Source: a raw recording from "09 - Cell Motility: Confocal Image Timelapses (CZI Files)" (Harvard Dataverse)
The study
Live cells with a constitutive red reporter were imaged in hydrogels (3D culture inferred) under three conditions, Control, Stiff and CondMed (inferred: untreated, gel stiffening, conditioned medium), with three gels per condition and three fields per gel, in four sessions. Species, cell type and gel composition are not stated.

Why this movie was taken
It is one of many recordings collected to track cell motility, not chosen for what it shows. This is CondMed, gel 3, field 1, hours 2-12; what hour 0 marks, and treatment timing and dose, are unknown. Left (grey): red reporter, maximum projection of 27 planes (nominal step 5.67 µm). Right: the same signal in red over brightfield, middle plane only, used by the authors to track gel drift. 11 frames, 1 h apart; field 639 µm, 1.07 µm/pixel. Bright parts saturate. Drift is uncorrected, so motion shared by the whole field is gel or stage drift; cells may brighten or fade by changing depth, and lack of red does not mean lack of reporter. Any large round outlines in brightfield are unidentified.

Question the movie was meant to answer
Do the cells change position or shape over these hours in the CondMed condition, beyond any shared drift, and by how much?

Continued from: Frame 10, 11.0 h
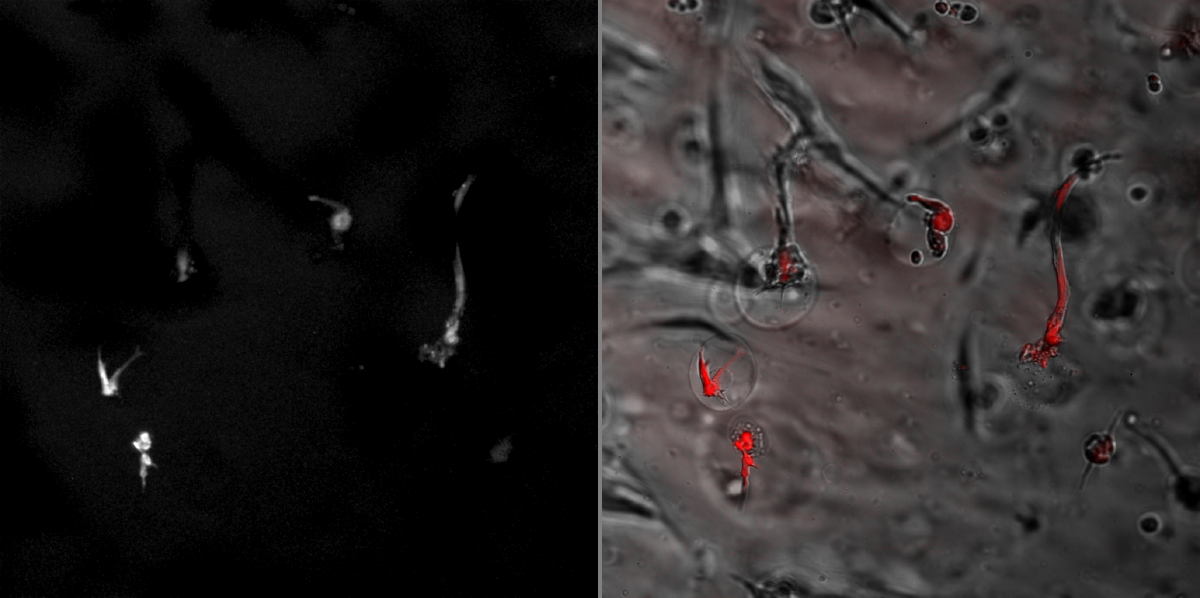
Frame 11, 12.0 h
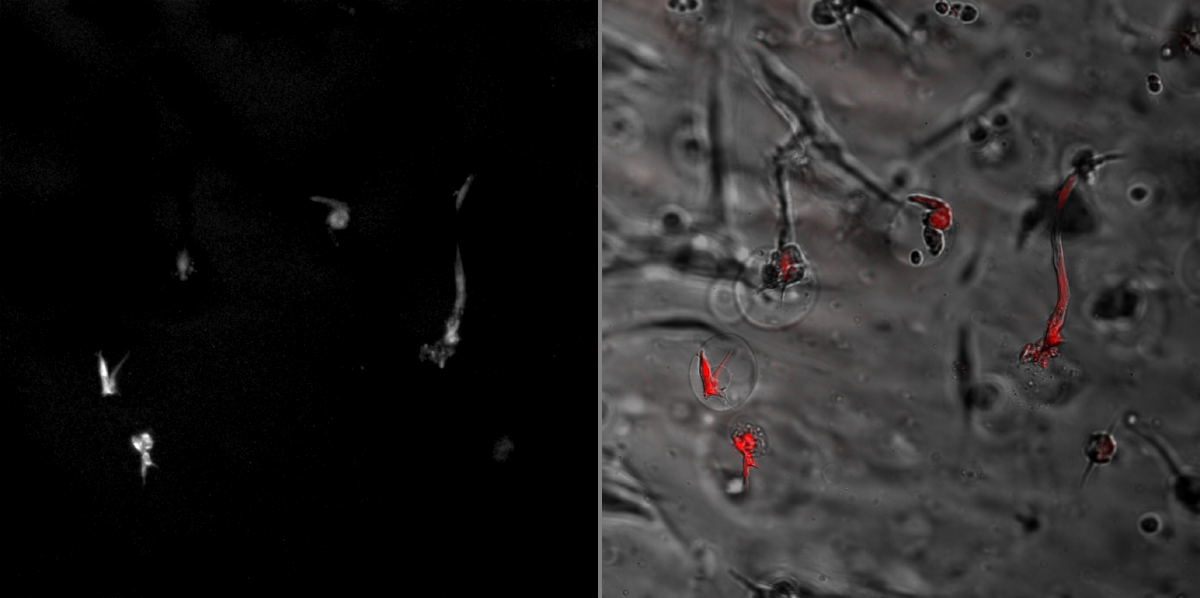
The tailed cell partly withdraws its inner prong, which loses about 8-10 µm and its remaining fork and swings roughly 15 µm toward the outer prong, narrowing the V. Its tip had already left the outline's upper edge at 11 h, so a freed tip reeled in by actomyosin tension is a likely explanation. The outer prong broadens and remains the brighter front, but gains no reach. The lower end stays put. Overall dimming could exaggerate the shortening of faint tips, but not the swing.

The central cell's arm keeps its tip position while its body moves another 3-5 µm toward it. A second small shift the same way strengthens the idea of traction on a gripping front. The compact cell broadens an upper side lobe and loses about 7 µm of its lower tip, while the longest cell remains stable.

Across these ten hours, the labelled cells mostly probe reversibly, with body shifts of about 20 µm at most, whereas some unlabelled neighbours moved farther. One field of conditioned medium cannot show whether the treatment caused either behaviour.

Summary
The labelled cells are scattered in a hydrogel and mostly reshape around near-fixed positions, while some unlabelled neighbours travel. In other 3D gels, actin-driven protrusion, adhesion and actomyosin contraction move cells; no actin or adhesion marker was imaged here, so that machinery is inferred. The tailed cell was most active. It shortened (4 h), re-extended (5 h), split its tail into two prongs (6 h) and alternated between them (7-12 h), while its rear pulled away from the rim of a round outline (8 h). Its thicker outer prong ended as the main reporter-filled front, probably after cytoplasm shifted into it.

The central cell lengthened a short arm early (3 h), sent a thin process along its round outline (10 h) and filled it with cytoplasm (11 h), and its body shifted toward it (11-12 h). The faint cell in the upper outline shortened and regrew a fine process. The compact and longest cells held position, and the latter's granular end did not progressively fragment. The longest cell's upper part dims from 6 h, when a blurred cell draws up beside it and later overlaps it, so shadowing explains this more simply than thinning.

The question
Largely answered for the labelled cells. They clearly change shape: tips of the tailed cell move about 5-35 µm in an hour. Relocation is small. Between 2 and 12 h, shared drift is about 3 µm; beyond it, the central cell's body moves about 15 µm and the tailed cell's labelled centre about 20 µm. The latter comes largely from its rear withdrawing about 30 µm, because its outer tip ends where it began. The other labelled cells shift no more than about 5 µm. Few cells are labelled, the projection hides movement in depth, and hourly sampling can miss faster cycles. Most cells that could be followed in two control fields shifted about 1-11 µm, and two in a second field of the same gel 1-2 µm. With so few cells, this cannot show whether conditioned medium caused the behaviour.

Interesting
1. The tailed cell's prongs remain within or at a round outline (6-12 h), and the central cell's arm follows another (10-12 h). These outlines could be pockets or stiffness boundaries that confine or guide cells. Similar outlines occur in control gel, so they are not specific to this treatment. The association is clear but its cause is uncertain. Labelling the gel and mapping local stiffness, with fine z-stacks, would test this.

2. The central cell's arm reaches toward the end of a diagonal, unlabelled strand (10-12 h). The cell may be making contact with a neighbour. Confidence is low, because the strand is blurred and may lie at another depth. A membrane dye with 3D imaging would show contact, and cutting the strand would test dependence.

3. Unlabelled cells move more than labelled ones. One below the labelled cells covers about 100 µm in three hours (2-5 h) and joins a bundle; another loses a long trailing arm (6 h), then moves about 40 µm toward and across the longest cell (6-12 h). They may sit in a softer or more open layer, or be a different population. Confidence is moderate for the movement and low for the cause, since depth is unknown and the first cell's identity between hours is inferred. Labelling all cells and imaging every few minutes in 3D would test this.

